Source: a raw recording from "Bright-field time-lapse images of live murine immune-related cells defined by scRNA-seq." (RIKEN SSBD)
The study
The depositors filmed single live mouse cells in bright field, then isolated each with an automated cell picker and profiled it by single-cell RNA sequencing, which gave its type. One set covers three cell lines (T cell, leukemia, hematopoietic progenitor), the other primary blood cells (CD4+ T, CD8+ T and B cells).

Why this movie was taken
It is one of many single-cell recordings pairing live images with a sequencing-defined type; it was not chosen for a particular event. This cell was assigned to the leukemia line; the lines were imaged as a mixture (inferred from the file name). Greyscale transmitted light, one focal plane, Nikon Ti2-E, 20x objective. There is no reporter; brightness is optical contrast and depends on focus. 30 frames, 1 min apart, 0 to 29 min. The field is a 32 x 32 µm crop, enlarged 4x to 400 x 400 px (0.08 µm per pixel), with fixed contrast and no averaging. The crop appears re-centred on the cell in each frame (inferred), so travel cannot be measured and surroundings may shift. Any other cell in view is of unknown type. No treatment, stimulus or control is recorded; medium, temperature and substrate are unknown.

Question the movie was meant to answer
No specific question is stated for this movie; what do the outline, surface and internal texture of this cell look like over 29 min, and do they change?

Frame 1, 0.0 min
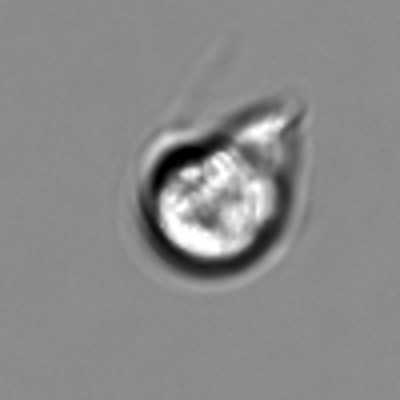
This is a single mouse leukemia-line cell, a blood-lineage cell that grows loosely attached or in suspension. Beneath its membrane, an actin-myosin cortex normally pulls the body toward a sphere. Where that cortex loosens or actin polymerises against the membrane, the cell can push out a bleb, a lamella or a uropod-like tail. A nucleus usually fills much of such a cell, with mitochondria, vesicles and granules packed into the remaining cytoplasm. The recording pairs this behaviour with a sequencing-defined identity; nothing is known to be stimulating the cell, so it tests what the cell does unprompted.

At the start the cell is polarised. Its main body is round and about 12 µm across, with a smooth, sharply refracting margin that suggests an intact membrane under tension. On one side the cytoplasm tapers into a pointed protrusion of roughly 5 µm, which could be a leading projection or a trailing tail; one frame cannot say which. A faint thread also runs outward from near the neighbouring shoulder, possibly a thin membrane process or retraction fibre, though its attachment is unclear. The interior is coarsely mottled, consistent with crowded organelles, but the nucleus cannot be outlined without a label and in one focal plane.

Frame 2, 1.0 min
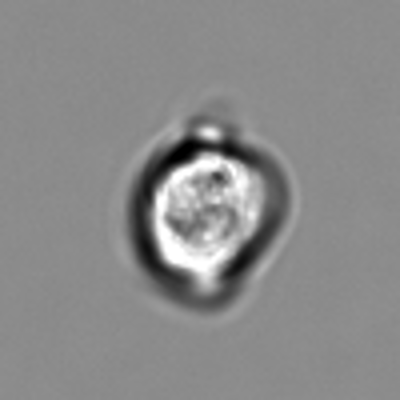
The cell has remodelled its surface within a minute, giving up the long pointed protrusion for a more compact body with several blunt projections. A small knob, about 3 µm wide, now sits at the pole nearest the old protrusion, while the opposite pole, smooth a minute ago, bulges outward, and one flank has a broad shoulder. Most likely actomyosin contraction drew the protrusion in, with the knob as its remnant, and cytoplasm was pushed out where the cortex was weaker or actin was assembling. Blebs and small lamellae both form this fast in other blood-lineage cells, and bright field cannot separate them here. A loosely held cell could also have rolled, foreshortening the protrusion and bringing another side into profile, so retraction is not proven.

The faint thread is no longer visible, having detached, retracted or left focus. The interior mottling is rearranged, which fits organelle movement, rolling or a focus shift. The margin remains continuous, with no sign of rupture.

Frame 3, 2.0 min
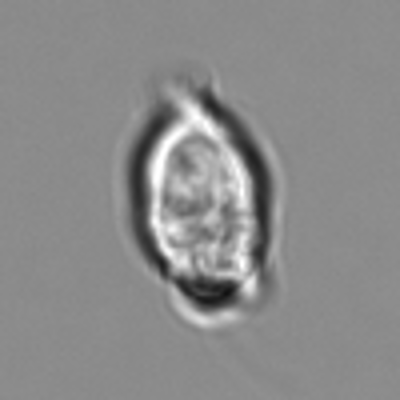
The cell has changed from a compact, knobbly body to a clearly elongated, two-ended one, stretching from about 16 to 20 µm while narrowing from about 13 to 11 µm. Lengthening with narrowing fits cortical contraction along the flanks, driving cytoplasm toward the poles, though rolling could also bring a longer axis into view. The flank shoulder has gone. The pole that held the knob now tapers to a frayed tip, so the knob may have been a site of renewed extension, not just a remnant. The opposite pole carries a blunt cap about 6 µm wide; its reversed contrast suggests it is thinner or at another height, as a lamella or bleb could be.

Against the faint fixed background the whole cell has moved about 14 µm toward its tapered end within this minute, leaving a very faint thread near the cap. That makes the cap the trailing end for now. Active crawling would fit, but a cell still this round and loosely held could also have been carried by the medium. Coarse granules crowd toward the cap, while a smoother oval zone, possibly the nucleus, lies toward the tapered end, an arrangement common in migrating leukocytes.

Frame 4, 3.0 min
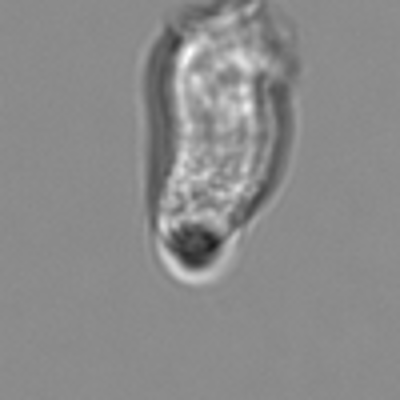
The cell has strengthened its front-to-back polarity, probably by actin assembly at one end. The pole that tapered to a frayed tip a minute ago has widened into a ragged, folded margin about 10 µm across, as a ruffling lamella would. The opposite cap persists as a smooth, rounded knob 6-7 µm wide, and the body narrows and curves toward it. The cell is now at least 22 µm long; the ragged end meets the crop edge, so its full extent is hidden.

Against the fixed background the cap has stayed put to within about 1 µm while the ragged end has extended at least 2-3 µm beyond its former tip. The ragged end is therefore the advancing front, and the smooth knob is probably the uropod, as in other crawling leukocytes. Fine granules crowd the cytoplasm just ahead of the cap, while the possible nuclear zone is no longer distinct. The flanks refract less strongly and the outline has grown, so the cell is probably flattening onto a surface, but a focus shift could contribute.

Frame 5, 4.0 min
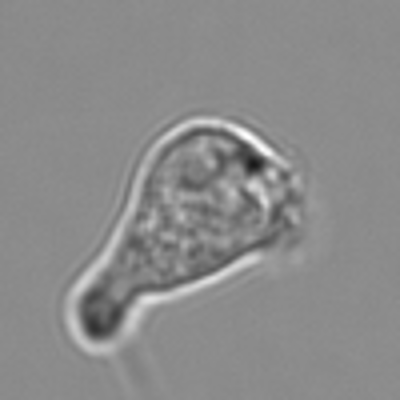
The cell has sharpened its tail into a uropod-like shape, probably by actomyosin squeezing the rear. The broad cap of a minute ago is now a rounded knob about 5 µm wide behind a neck of roughly 4 µm, while the main body has swollen to about 12 µm. A faint, out-of-focus band trails from beside the knob, as a retraction fibre would, adding support for this end being the rear.

At the opposite pole the ragged margin persists but has narrowed to about 7 µm, so the front is probably still ruffling over a smaller width. The long axis has swung by about 45°, while the rear knob stayed within about 1 µm of where it was. The body and front have thus turned around a fixed rear, which fits steering, or pivoting, about an anchored tail. Fine granules fill the body up to the neck, and a rounded zone of 3-4 µm nearer the front could be a vacuole or part of the nucleus.

The strong dark rim and bright interior of the first minutes have given way to low contrast inside a thin bright rim, and the cell covers about a third more area than at 0 min. This fits a rounded cell that has spread and flattened onto a surface, although a lowered focal plane could account for the reversed rim.

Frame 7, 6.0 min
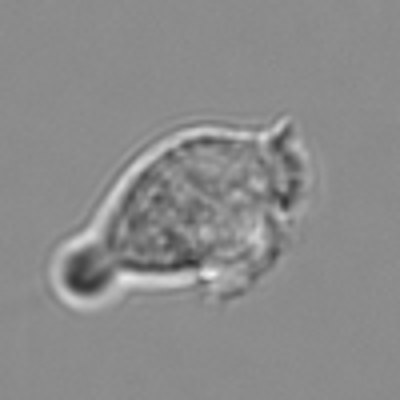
The cell is broadening its ruffling front while pinching its rear more sharply, so the two-ended polarity now looks sustained. It is also travelling front first: against the fixed background the rear knob has moved about 7 µm toward the front since 4 min, most of it in the first minute. The ragged margin has widened from about 7 to 15 µm and has split into two folded lobes with a small upturned spike, probably actin-driven lamellae lifting and folding. Ruffling was strongest on one shoulder at 5 min and then spread to the opposite flank as the body axis turned on by a further 10-15° in the same sense, so competing protrusions may be steering the front.

At the rear, the neck was broad at 5 min and then narrowed abruptly, leaving a round knob of 4-5 µm without resolvable granules. Actomyosin constriction would fit, perhaps holding organelles in the body, where granules stop at a curved border; the knob may also lie out of focus. The trailing fibre has gone from view, by release, retraction or defocus. The rounded zone near the front persisted at 5 min but is now indistinct, so its identity remains open.

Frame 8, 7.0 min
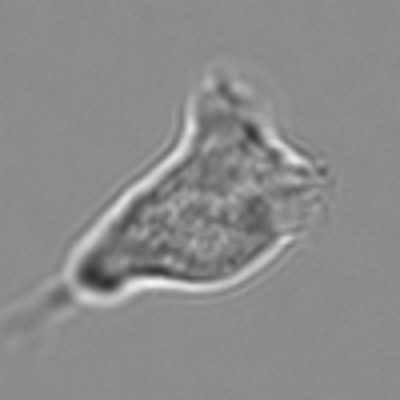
The cell has split its front into two competing protrusions, probably by concentrating actin assembly at two sites while the membrane between them is pulled taut. One lobe, about 5 µm wide, now extends roughly 5 µm to the side and ends in a frayed, out-of-focus tip. The other continues along the body axis as a thin sheet with fine parallel streaks, which could be folds or actin-rich ribs. The folded margin on the opposite flank has given way to a smooth edge, so ruffling there has withdrawn or left focus.

At the rear, the neck has opened and the knob has merged into a tapering tail, so the pinch at 6 min was transient. Relaxed constriction or stretching of the tail would both fit. Granules still thin out toward its tip. A faint band, 2-3 µm wide, again trails beyond the crop; earlier defocus or newly drawn-out membrane could explain its return. The tail has moved about 4 µm forward against the fixed background in this minute, so the band does lie behind an advancing rear, as a retraction fibre would.

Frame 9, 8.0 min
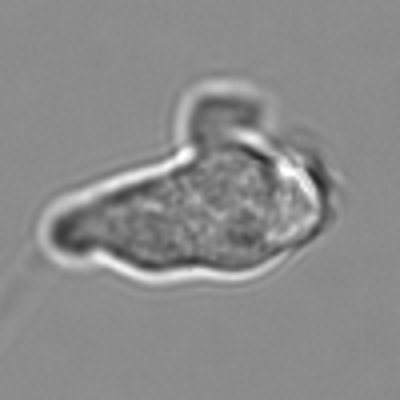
The cell has advanced quickly while still carrying two protrusions, moving about 6-7 µm frontward and sideways against the fixed background, tail included. The side protrusion has changed character on the way. Within a minute, it has lost its frayed tip and become a smooth, square-ended projection about 5 µm wide and 4-5 µm long. Granules stop at its base, where the body's own margin partly continues across, as a retained cortex would beneath a bleb. A lamella that has stopped ruffling and lifted off the focal plane would look similar, and its blurred edge and flat end favour that slightly.

The axial sheet has rounded into a compact rim with layered, sharply refracting folds, probably because actin-rich membrane is curling back over the body. The front is therefore folding even as the cell moves forward.

The tail has rounded again to a 4-5 µm knob, with a shallow indentation along the nearby flank, which fits renewed local contraction. Its trailing band is much fainter and more steeply angled, so the fibre may have thinned, shifted or defocused as the body axis turned roughly 20°.

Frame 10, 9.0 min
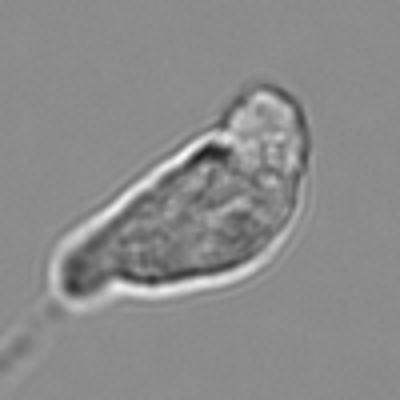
The cell has resolved its split front into a single leading lobe, restoring one clear axis. The two projections have given way to a rounded lobe about 7 µm wide, and the body is about 25 µm long as its axis swung roughly 15-20° toward the former side lobe. With the tail almost stationary against the fixed background, the new lobe sits only 3-5 µm from where the side lobe stood, while the margin where the axial rim stood has drawn back. The side lobe, or actin assembly beside it, was therefore probably kept as the front and the axial rim withdrawn, though a minute's gap could hide a more complex exchange. The lobe's thin, sharp edge and textured interior suggest cytoplasm is filling it, with coarse spots near its base, so it looks less like an empty fold. Actin assembly concentrated at one site would explain this, though bleb-like inflow could contribute.

The flank indentation has smoothed out, while the 4-5 µm tail knob persists. Its trailing band is clearer and now nearly in line with the body, with a darker swelling along it. A retraction fibre tethering the rear would fit, possibly under tension, but refocusing could also have revealed it.

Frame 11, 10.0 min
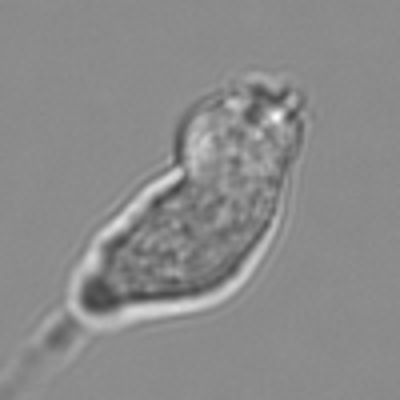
The cell is moving its contents forward into the leading lobe while drawing up its tail, as crawling leukocytes do when actin pushes the front and actomyosin squeezes the rear. The lobe has widened from about 7 to 9-10 µm, and the notch at its base now lies 13-14 µm from the tail instead of about 18, although total length is nearly unchanged at 24-25 µm. Granular cytoplasm runs into the lobe without a border, strengthening the view that it is filled rather than an empty fold. Its smooth, rounded side bulge resembles bleb-like inflow, while a small, ragged crest at the tip suggests actin-driven ruffling has resumed; both may be contributing.

At the rear, the knob has lost its neck and shrunk to a blunt, granule-poor tip about 3 µm wide. The trailing band is clearer beside it, with a darker swelling nearer the tail. Membrane could be drawn back into the cell, but refocusing or a different swelling would look similar.

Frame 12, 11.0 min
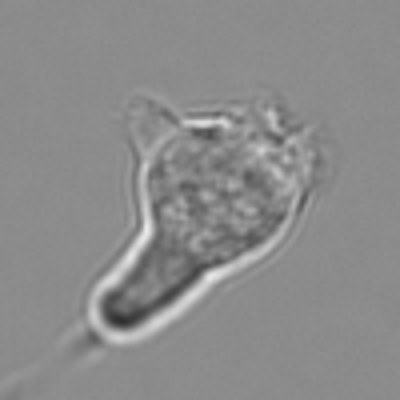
The cell has slid backward along its own trailing band by about 5 µm against the fixed background, tail and body together, reversing the travel of the earlier minutes. Loss of grip at the front, with recoil of a stretched tether at the rear, would explain a shift along this line, though movement of the medium or plate could also contribute. As it slid, the rear became a distinct uropod-like tail. The notch behind the leading lobe has gone, and lobe and body now form one rounded mass about 13 µm wide, followed by a near-parallel tail about 5 µm wide and 7 µm long. Total length is still about 23-24 µm, so cytoplasm appears redistributed within the cell, as actomyosin contraction at the tail's base would do. Coarse granules largely stop there, perhaps held back by the narrowing.

The front has a ruffled margin about 9 µm wide and, on the neighbouring shoulder, a clear triangular flap about 4 µm across. The body's edge continues beneath this flap and granules are absent, favouring a thin lamella over a cytoplasm-filled bleb. The trailing band persists but is fainter, with a dark swelling now abutting the tail; the swelling, too, lies farther back than at 10 min, so it has probably moved with the cell.

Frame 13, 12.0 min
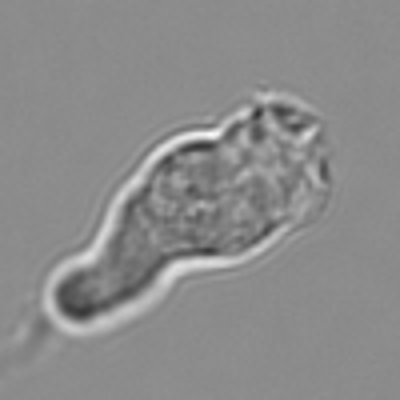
The cell has stretched because its rear kept sliding back while its front held position. It has lengthened from about 24 to 26-27 µm and its main body has narrowed from about 13 to 10-11 µm; against the fixed background the tail has retreated about 3.5 µm along the trailing band, whereas the leading edge has hardly moved. A rear pulled back by a tether, with the front still gripping, would explain this better than cytoplasm being pushed forward, although contraction of the flanks could add to the narrowing. The triangular flap has disappeared and a smooth, convex, sharply refracting margin now lies there, so that thin lamella was probably withdrawn or folded back, though it could have left the focal plane. At the front, a folded margin about 9 µm wide persists with a thin, faint edge, while textured cytoplasm reaches close behind it.

The tail remains about 5 µm wide with a rounded tip, but now merges more gradually into the body along one flank. Coarse granules still largely stop near its base, supporting sustained segregation of organelles from this uropod-like rear. Its trailing band is wispier and still meets the tail at a dark spot; thinning or defocus would fit.

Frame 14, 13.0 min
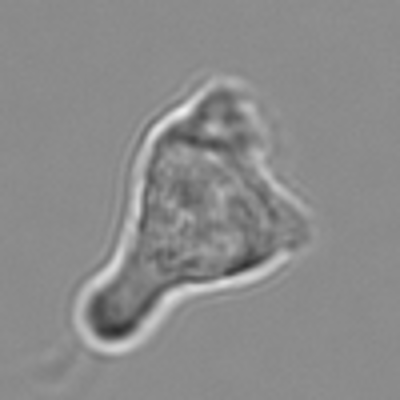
The cell has split its front again while being drawn back as a whole. Against the fixed background it has moved another 5 µm rearward along the trailing band, and this time the front withdrew too, which accounts for the shortening to about 23 µm. Recoil toward an anchored tether after the front lost its grip would fit, though movement of the medium could contribute. Actin assembly has probably become concentrated at two corners, which now lie about 14 µm apart, with a nearly straight margin stretched between them like membrane under tension. One corner is a folded lobe about 8 µm wide, set off by a dark crease at its base, as a lamella curling over the body would be. The other is a thin, pointed wedge. A curved internal border continues beneath it and coarse granules largely stop there, which favours a flat lamella spreading from the rounded body over a cytoplasm-filled bleb. That border could be the body's edge or part of the nuclear outline.

The tail stays about 5 µm wide and granule-poor, so rear identity holds while the front reorganises. Its trailing band is fainter and bends away, as a fibre would if it went slack when the rear moved toward its anchor; thinning or defocus are also possible.

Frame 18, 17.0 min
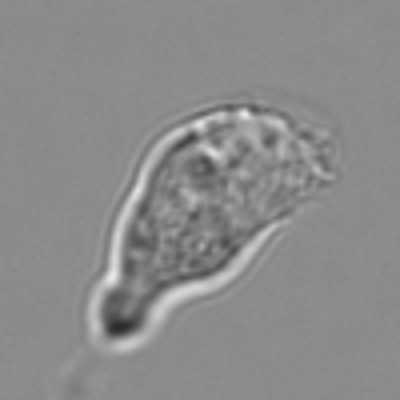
The cell resumes its forward travel, rear last, while it repeatedly rebuilds its front. The two-cornered front disappeared within a minute as the body became a single elongated axis, its far end hidden by the crop edge. Over that minute the tail advanced about 6 µm against the fixed background while a bend in the trailing band moved only about 2 µm, so the fibre lengthened behind the cell, as an anchored retraction fibre would. By 15 min the tail had advanced another 3 µm and the cell had shortened to about 21 µm and broadened to 15-16 µm, with ruffles at several sites and a smooth bulge on one flank. By 16 min that bulge was a rounded lobe about 6 µm wide, filled with granules and angled back toward the tail. Its contents favour cytoplasm flowing in behind a weakened cortex, as in a bleb, over a thin lamella.

The lobe is now gone, probably drawn in by cortical contraction, although rolling could contribute. Travel has nearly paused, and the body curves toward one small ruffled tip about 4 µm across, suggesting that actin assembly there has won for now.

The tail has shortened from about 7 to 4 µm and remains granule-poor. At 16 min its trailing band joined the knob directly; its present faintness may reflect thinning or defocus.

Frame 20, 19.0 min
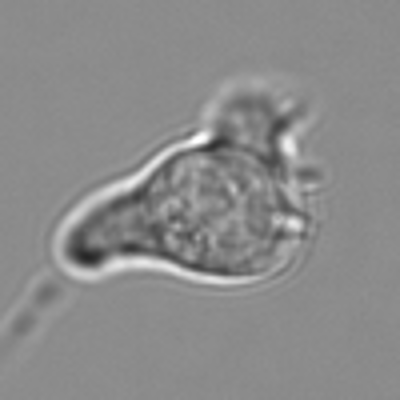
The cell is travelling fast, tail last, while it reopens competition at its front. Against the fixed background the rear has advanced about 14 µm in two minutes, roughly 5 and then 9 µm. By 18 min both flanks pinched in sharply, dividing a rounded, granular body about 13 µm wide from a smoother rear about 9 µm long. Actomyosin contraction behind the body would explain this, pressing organelles, and perhaps the nucleus, forward. The notches then softened into a tail about 7 µm long, still poor in coarse granules.

At 18 min a long fold ran along one shoulder, probably a lamella seen nearly edge-on. In its place there is now a blurred lobe 5-6 µm wide, with the body's margin continuing beneath it. This favours a sheet lifting out of focus, though a bleb remains possible. Several short projections along the front suggest scattered actin assembly, so the single tip of 17 min did not keep its lead.

The body has swung about 25°, while the trailing band is now clearer and beaded. Because the rear itself moved so far, this is a turn made during travel, not a pivot about a fixed tail; the band may be drawn out behind it. Drift of the medium could add to the displacement.

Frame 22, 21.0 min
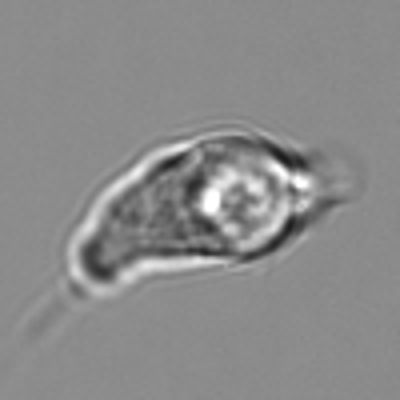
The cell has made one more long advance and then almost stopped, withdrawing a competing side protrusion as it did so. Against the fixed background it moved about 9 µm frontward by 20 min, tail included, but only 1-2 µm in the next minute. By 20 min the blurred shoulder lobe had become a sharp, pointed projection about 5 µm long, while ruffling gathered at the far end. The projection's base opened into the body without the margin I saw crossing it at 19 min, so cytoplasm probably filled it and my lifted-sheet reading looks less likely. It vanished within the next minute, as cortical contraction could achieve, though rolling could hide it.

The front half now shows reversed edge contrast around a bright, mottled round zone about 7 µm wide, and ends in a faint lobe. Tilting of the cell, with the front raised, would fit, because the rear keeps its contrast; the zone may be the nucleus or simply the rounded front acting as a lens. A front lifted off its support could also explain the loss of speed.

The tail has broadened into the body and fine texture reaches nearer its tip, suggesting relaxed constriction. A dark swelling now abuts the tail; it may have been carried along or drawn in, or may not be the same one.

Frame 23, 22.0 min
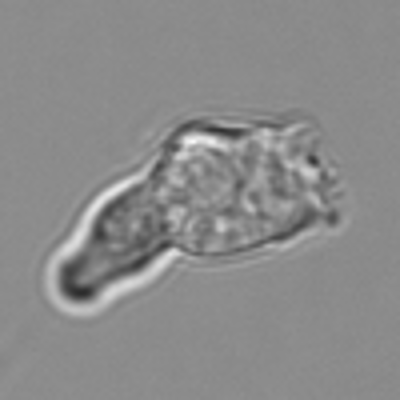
The cell has brought its front back into the focal plane and redrawn the boundary between body and tail, so the relaxed constriction I inferred at 21 min was brief. The raised-looking front now ends in a ragged margin about 8 µm wide, with several short spikes and a small dark knob at one corner, as renewed actin assembly in small ruffles would produce. The bright round zone has given way to fine granular texture across the body. This favours a rounded front acting as a lens over a nucleus, and fits that front lowering or flattening, though a focus shift could contribute.

Behind it, both flanks step inward to a tail about 10 µm long, narrowing from roughly 6 to 4 µm, while total length stays near 24 µm. Actomyosin squeezing the rear would explain this. Texture enters the tail's base but fades toward its tip, so organelle exclusion is partial. The trailing band and its swelling have almost vanished, through reabsorption, release or defocus.

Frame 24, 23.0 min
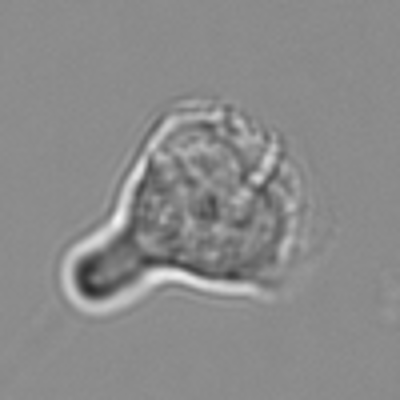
The cell has pulled its front back and rounded its body, so its contents now fill a broad mass ahead of a short tail. It has shortened from about 24 to 21 µm and widened from about 10 to 15-16 µm. Against the fixed background the tail tip has hardly moved while the leading edge has withdrawn about 4 µm, so the shortening comes from the front. The tail is now only 6-7 µm long and about 4 µm wide, and the border between body and tail has shifted 2-3 µm rearward; the wider tail base has therefore probably been absorbed into the rounding body. The texture that entered this base at 22 min now stops at a curved border, so the partial organelle exclusion has become nearly complete. Actomyosin tension around the body and tail would explain this; rolling could also change the outline.

The ragged front has become a thin, scalloped rim around the body's far side, with an internal edge along part of it, as a spreading lamella would show. A sharp fold about 4 µm long runs inward from this rim, probably membrane creasing or a ruffle seen edge-on. Actin assembly thus seems spread along an arc, while the uropod-like rear keeps its position. The trailing band remains barely visible.

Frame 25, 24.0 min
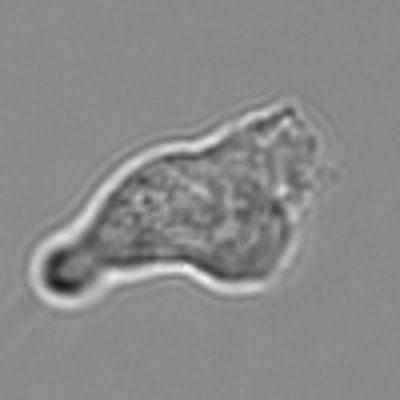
The cell has gathered its spread-out ruffling back toward one side of the front and elongated again, from about 21 to 25 µm, so the broad lamella I described at 23 min was short-lived. Actin assembly is probably now concentrated in a crumpled margin about 9 µm wide, with a pointed corner at one end. The neighbouring shoulder has become a smooth, rounded bulge, as if ruffling had stopped there and cortical tension had reshaped it. The inward fold is gone, perhaps absorbed into the crumpled margin.

Behind the front, the body has narrowed to roughly 9-10 µm and one flank now curves inward, which fits contraction along the sides, though rolling could contribute. Granular cytoplasm tapers back to a rear knob about 4 µm wide, and the clear tail has shortened from 6-7 to about 4-5 µm. Part of its base has probably been refilled as the rear constriction eased, while the tip stays granule-poor. The trailing band is still barely visible beside the knob.

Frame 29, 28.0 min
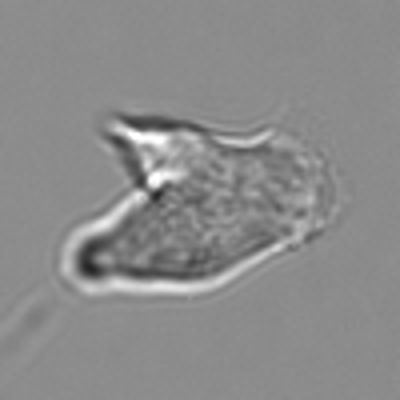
The cell keeps its rear in place while its front forms anew and a large side projection rises from one flank. By 25 min the crumpled front had spread into a ruffled margin about 14 µm wide with a thin-rimmed shoulder lobe. That lobe was then absorbed into a smooth flank, probably by cortical tension, and ruffling gathered at one corner as small curled folds.

Within the last minute, the flank has thrown out a pointed projection about 5-6 µm long, angled back toward the tail. Its reversed edge contrast suggests that it lies at another height. It may be a lifted actin-rich lamella or a ruffle swept rearward, but no body margin clearly crosses its base, so cytoplasm could be entering. Meanwhile the front has become a thin, rounded lamella about 9 µm wide.

The cell has shortened from about 25 to 22-23 µm, and texture now runs almost to the blunt rear tip, so organelle exclusion has weakened. The trailing band has become clearer and meets the tail, supporting a retraction fibre, although refocusing could contribute.

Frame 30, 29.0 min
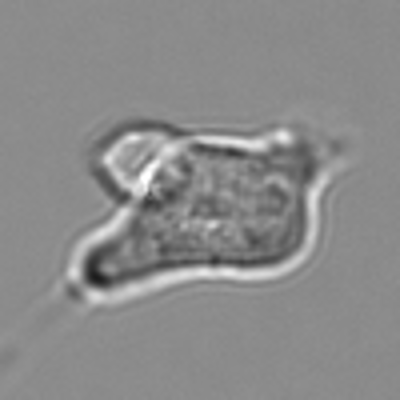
The cell has withdrawn most of its broad front lamella and reshaped its side projection, ending the recording with its rear still in place. The pointed projection has become a blunt lobe about 6 µm wide and 4 µm long. The body's margin now clearly crosses its base, granules stop there, and faint streaks run inside it, so a thin, folded actin-rich lamella looks likelier than the cytoplasm-filled projection I left open at 28 min.

The front now has a smooth, sharply refracting face, as cortical tension would produce after actin assembly eased. A small, blurred tip about 3 µm wide remains at one corner; rolling or tilting could contribute.

The rear stays blunt, and its trailing band meets it directly, supporting a retraction fibre. One dark swelling abuts the tail and another lies about 9 µm behind it, where at 28 min a single swelling lay 5-6 µm behind. The cell has moved less than 1 µm against the fixed background, so its advance cannot account for these positions. Either a swelling has slid along the fibre or different swellings have come into focus or formed.

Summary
The cell behaves like a polarised, motile leukocyte: a persistent rear coupled to a front that it rebuilds almost every minute. Actin assembly probably drives the ruffles and lamellae, while actomyosin contraction narrows the flanks and tail; neither was labelled. At 0 min a round, strongly refracting body about 12 µm across carried one pointed protrusion. By 4 min the cell had lengthened beyond 20 µm, lost most of its refraction and covered about a third more area, probably by spreading onto a surface, with ruffling opposite a smooth, uropod-like knob. The front then split at 7 min, merged at 9 min, split again at 13 min, and repeatedly spread, folded or withdrew until 29 min, when a blunt side lobe and a small tip remained. The rear kept its identity but cycled between a pinched knob (6 min), a long tail (11, 18 and 22 min) and a broader taper (21 and 28 min). Judged against the faint fixed background, the tail advanced about 19 µm from 4 to 10 min, slid back about 14 µm by 13 min, advanced about 32 µm by 21 min (up to 9 µm/min) and then stayed within a few µm. The ruffled end led both advances. A trailing band, seen intermittently from 4 min, suggests a retraction fibre. No division or rupture was visible. Crawling is likely, but drift of the medium or plate was not excluded.

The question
The movie answers this partly. The outline clearly changes, from round with one protrusion (0 min) to two-ended (6 min), long-tailed (11 min), single-axis (21 min) and side-lobed (29 min). The surface pairs smooth, apparently taut flanks with ruffles, folds and lobes that last minutes or less; thin lamellae are convincing at 11 and 29 min, where the body margin crosses beneath them. The texture stays granular, and its distribution toward the tail varies. Finer internal changes are uncertain because contrast reverses with height or focus (0 and 21 min against 6 min). The nucleus was never identified, and one cell cannot define the leukemia line's behaviour.

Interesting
1. The rear persists while the front repeatedly splits, and the cell travels with this rear behind. A stable contractile rear could maintain polarity without a known stimulus while protrusions compete. I am fairly confident of the pattern, not its cause. Labelled F-actin and myosin II, with ROCK or Arp2/3 inhibition in an uncropped field, would test this.

2. The tail tip is often granule-poor, most clearly at 11 and 23 min, and texture reaches further when the tail broadens. In other motile leukocytes the uropod gathers lysosomes (PMC8184920) and, in T cells, the microtubule-organising centre (PMC3826749), so narrowing may exclude coarse organelles here. Confidence is moderate, because lensing or defocus could hide granules. Mitochondrial, lysosomal and nuclear dyes imaged as z-stacks would show whether exclusion follows neck width.

3. From 10 to 13 min the cell moved backward along its trailing band, and from 13 to 14 min a bend in the band stayed nearly still while the tail moved on. An anchored, elastic fibre that can pull the cell back would explain both, but a shift of the medium or plate could mimic the first. The band's dark swellings could be membrane beads, migrasomes, which form on retraction fibres in other cells (PMC5674152), or debris. Confidence is low to moderate. Neighbouring cells as a drift reference, cutting the band, a membrane dye and TSPAN4 labelling would distinguish these.

